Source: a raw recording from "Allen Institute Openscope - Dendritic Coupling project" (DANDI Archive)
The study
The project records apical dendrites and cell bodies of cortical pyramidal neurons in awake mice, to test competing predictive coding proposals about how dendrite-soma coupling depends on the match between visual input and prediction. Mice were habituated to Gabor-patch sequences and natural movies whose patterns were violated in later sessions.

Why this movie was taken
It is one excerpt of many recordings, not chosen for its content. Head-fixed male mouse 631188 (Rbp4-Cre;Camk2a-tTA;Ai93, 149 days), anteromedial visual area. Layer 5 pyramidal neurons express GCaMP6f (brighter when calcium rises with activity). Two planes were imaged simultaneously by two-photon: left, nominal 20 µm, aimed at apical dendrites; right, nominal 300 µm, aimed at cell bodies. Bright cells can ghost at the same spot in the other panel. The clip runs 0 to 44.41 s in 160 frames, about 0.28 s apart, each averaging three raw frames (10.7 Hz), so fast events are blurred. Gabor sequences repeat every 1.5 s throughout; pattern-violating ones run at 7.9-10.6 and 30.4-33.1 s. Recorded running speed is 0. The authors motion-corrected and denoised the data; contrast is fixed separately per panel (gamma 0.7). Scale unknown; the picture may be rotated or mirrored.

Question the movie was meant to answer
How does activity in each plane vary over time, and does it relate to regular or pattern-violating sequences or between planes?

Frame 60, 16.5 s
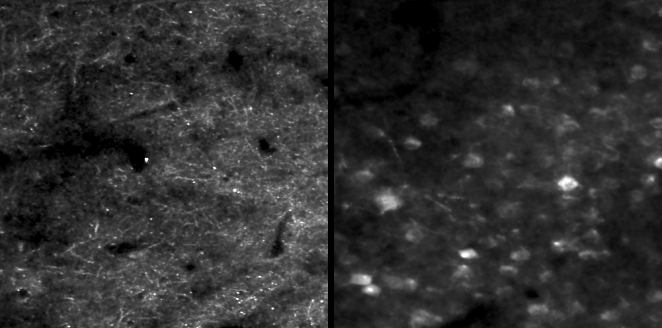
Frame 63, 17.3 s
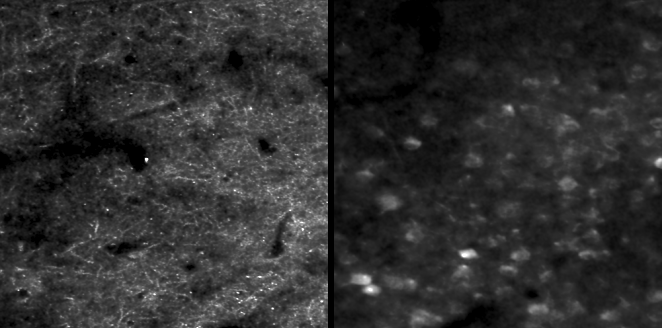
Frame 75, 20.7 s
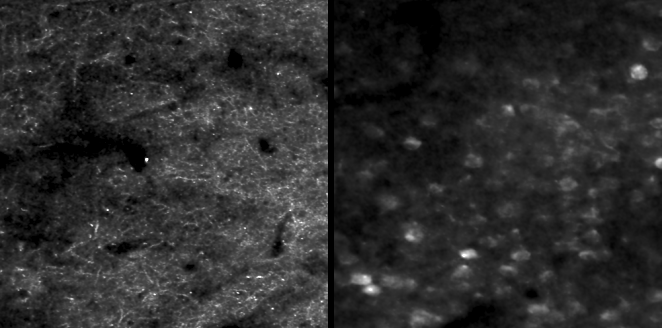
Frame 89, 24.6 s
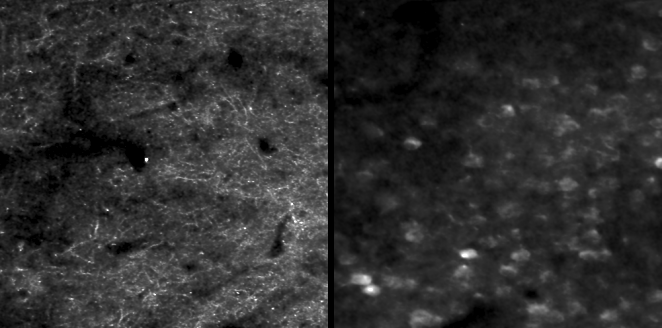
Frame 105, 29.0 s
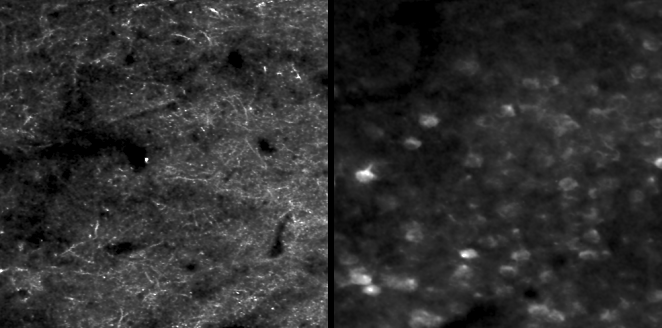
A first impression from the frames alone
Two neurons burst at different, narrow phases of the 1.5 s sequence but skip most cycles. Seen: one cell starts 0.9 to 1.0 s into a sequence in all five main bursts, and the other at 1.1 to 1.5 s in nearly all of its bursts. Each is silent in most cycles. Inference: timing is set by the stimulus while the decision to fire is gated by something else, such as arousal, ongoing network state or adaptation. Preference for one image or the blank would explain the timing but not the skipping. The summary's control clips showed no such rhythm in natural movies, which supports a stimulus origin, but a weaker one the next day.

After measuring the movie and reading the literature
Two cells fire at set points, skipping cycles
In one 44-second clip, one brain cell brightened 5 times in 29 repeats of a picture sequence, always at the same point, and another brightened 11 times at a looser, later point; why they skip the other repeats could not be tested.

The movie shows layer 5 cell bodies in the anteromedial visual area while a 1.5 s sequence of four Gabor images and a blank repeats. The cause of the skipping, the most interesting part of the claim, could not be tested: neither the orientation table nor pupil data was available. What is seen is timing.

Cell A starts 5 of 5 bursts 0.84-1.00 s into a sequence (R=0.97), and no other scanned period aligns them as well. Cell B places 10 of 11 bursts between 1.12 s and just past the wrap, but its spread is 0.22 s and periods near 0.82 and 1.8 s fit it as well. So 'narrow' holds for A only. The phases differ by 0.34 s (p=0.009). Both cells were chosen after the fact; allowing for the best of 15 cells, p=0.020. A fires in 5 of 29 cycles and B in 11. In the skipped cycles clear of earlier bursts (20 for A, 10 for B) steps are close to zero, though very small responses of A remain possible.

The three-frame averaging did not create A's locking in simulation; it does make the absolute phase uncertain by about 0.1 s. Motion and duplicated frames are excluded. The excerpt is only 44 s of a long session.

Locking recurs in one of three other Gabor movies, the same mouse next day (3 of 12 cells), where B locks at a different phase and A fires only twice. It is absent in one other mouse and untestable in a third movie. In natural movies 0 of 30 cells lock in the same mouse, but a population test in another mouse gave a false positive, and pooled scans peak slightly higher at periods other than 1.5 s. A stimulus origin for the timing is thus likely, not secure.

The reader argued that image preference cannot explain skipping. That assumes identical repeats. In the lab's earlier paradigm patch orientations are redrawn every sequence around one of four means. If that holds here, which the record does not say, tuning would produce much of the skipping. Evidence for an internal gate is mixed: other cells are more active when A fires (p=0.02), not when B does; prior population level differs little; shared cycles and adjacency show nothing. Shared activity also occurs in natural movies. Violating sequences made no detectable difference (A 0 of 4, B 2 of 4).

No paper on this dataset was found. The nearest opened, PMC10192216, plots single-sequence traces in the same design; PMC8397750 reports precisely timed, variable-strength responses. What remains new is two counted examples in AM. The decisive test is to sort full-session cycles by stored orientation, then ask whether remaining skips follow pupil or network state.

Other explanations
1) Internal gating by network state, arousal or adaptation as the main cause of skipping (about 20%). For: cells share active cycles beyond circular shifts (variance 5.25 against 3.35, p=0.021); others are more active when A fires (5.6 against 3.25 cells, p=0.021). Against: not for B (3.73 against 3.28, p=0.33); mean apical and neuropil levels before fired and skipped cycles differ by under 0.3 SD (no formal test); A and B share 3 cycles, p=0.27; the same sharing occurs in natural movies, and a shared image feature predicts it too. Adaptation: adjacent fired cycles A 0 (0.68 expected), B 3 (3.79 expected), so no evidence either way; B can fire in consecutive cycles 5, 6, 7. Running is 0 throughout, so running changes are not the gate.
2) Chance after selection (about 12%). For: 5 and 11 events, one clip; B is not specific to 1.5 s; a population false positive in one natural movie. Against: familywise p=0.020 here and 0.003 next day; only 4% of control periods gave as good a best cell.
3) Averaging, crosstalk, motion or splicing (about 3%). Averaging did not create A's locking in simulation; no shift or duplicates. Contrast is set per panel, so which panel is the source of the shared signal was not measured; the shapes are those of somata.
4) Pattern-violation effect: A 0 of 4 violating against 5 of 25 regular cycles (Fisher p=1.0); B 2 of 4 against 9 of 25 (p=0.62). No evidence, and too few to exclude.

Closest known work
Nearest: PMC10192216 (opened in part): same 1.5 s A-B-C-D-blank design from the lab's earlier project; plots single-sequence traces of example ROIs; orientations redrawn each sequence, positions each session. Differs: dandiset 000037; no analysis of skipped cycles in the passages read. Left as new: two example cells in AM with counts of fired and skipped cycles, a small extension.
PMC10860604 (opened in part): same paradigm; orientation increasingly decodable from A to D/U images. Differs: VisP, no per-cycle burst timing in the passages read.
PMC8397750 (opened in part): V1 cells fire in episodes precise in time but variable in rate across repeats of a natural movie. Same form; differs in area, stimulus and time scale.
Not opened, abstracts only: PMC7018721 and PMC4040453, sparse or variable V1 responses; PMC8186908, all-or-none evoked population responses in auditory cortex, a lead for gating.

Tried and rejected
Interval shuffle (the reader's proposed refutation): uninformative for A (p=0.50), as its intervals are all near multiples of 1.5 s; for the population p=0.015 here but 0.94 next day. Pooled period scan: 1.82 s scored slightly above 1.50 s here, and 1.64 s above 1.50 s next day, so pooled locking is not cleanly specific. Pre-event apical or neuropil level as a gate: small differences only. Responses in skipped cycles: none clear. Adjacency and shared-cycle tests: null. Averaging simulation: cannot make A's locking. First registration script failed, redone in a check. The reader's 'weaker the next day' does not hold for B, which was tighter, and cannot be judged for A.

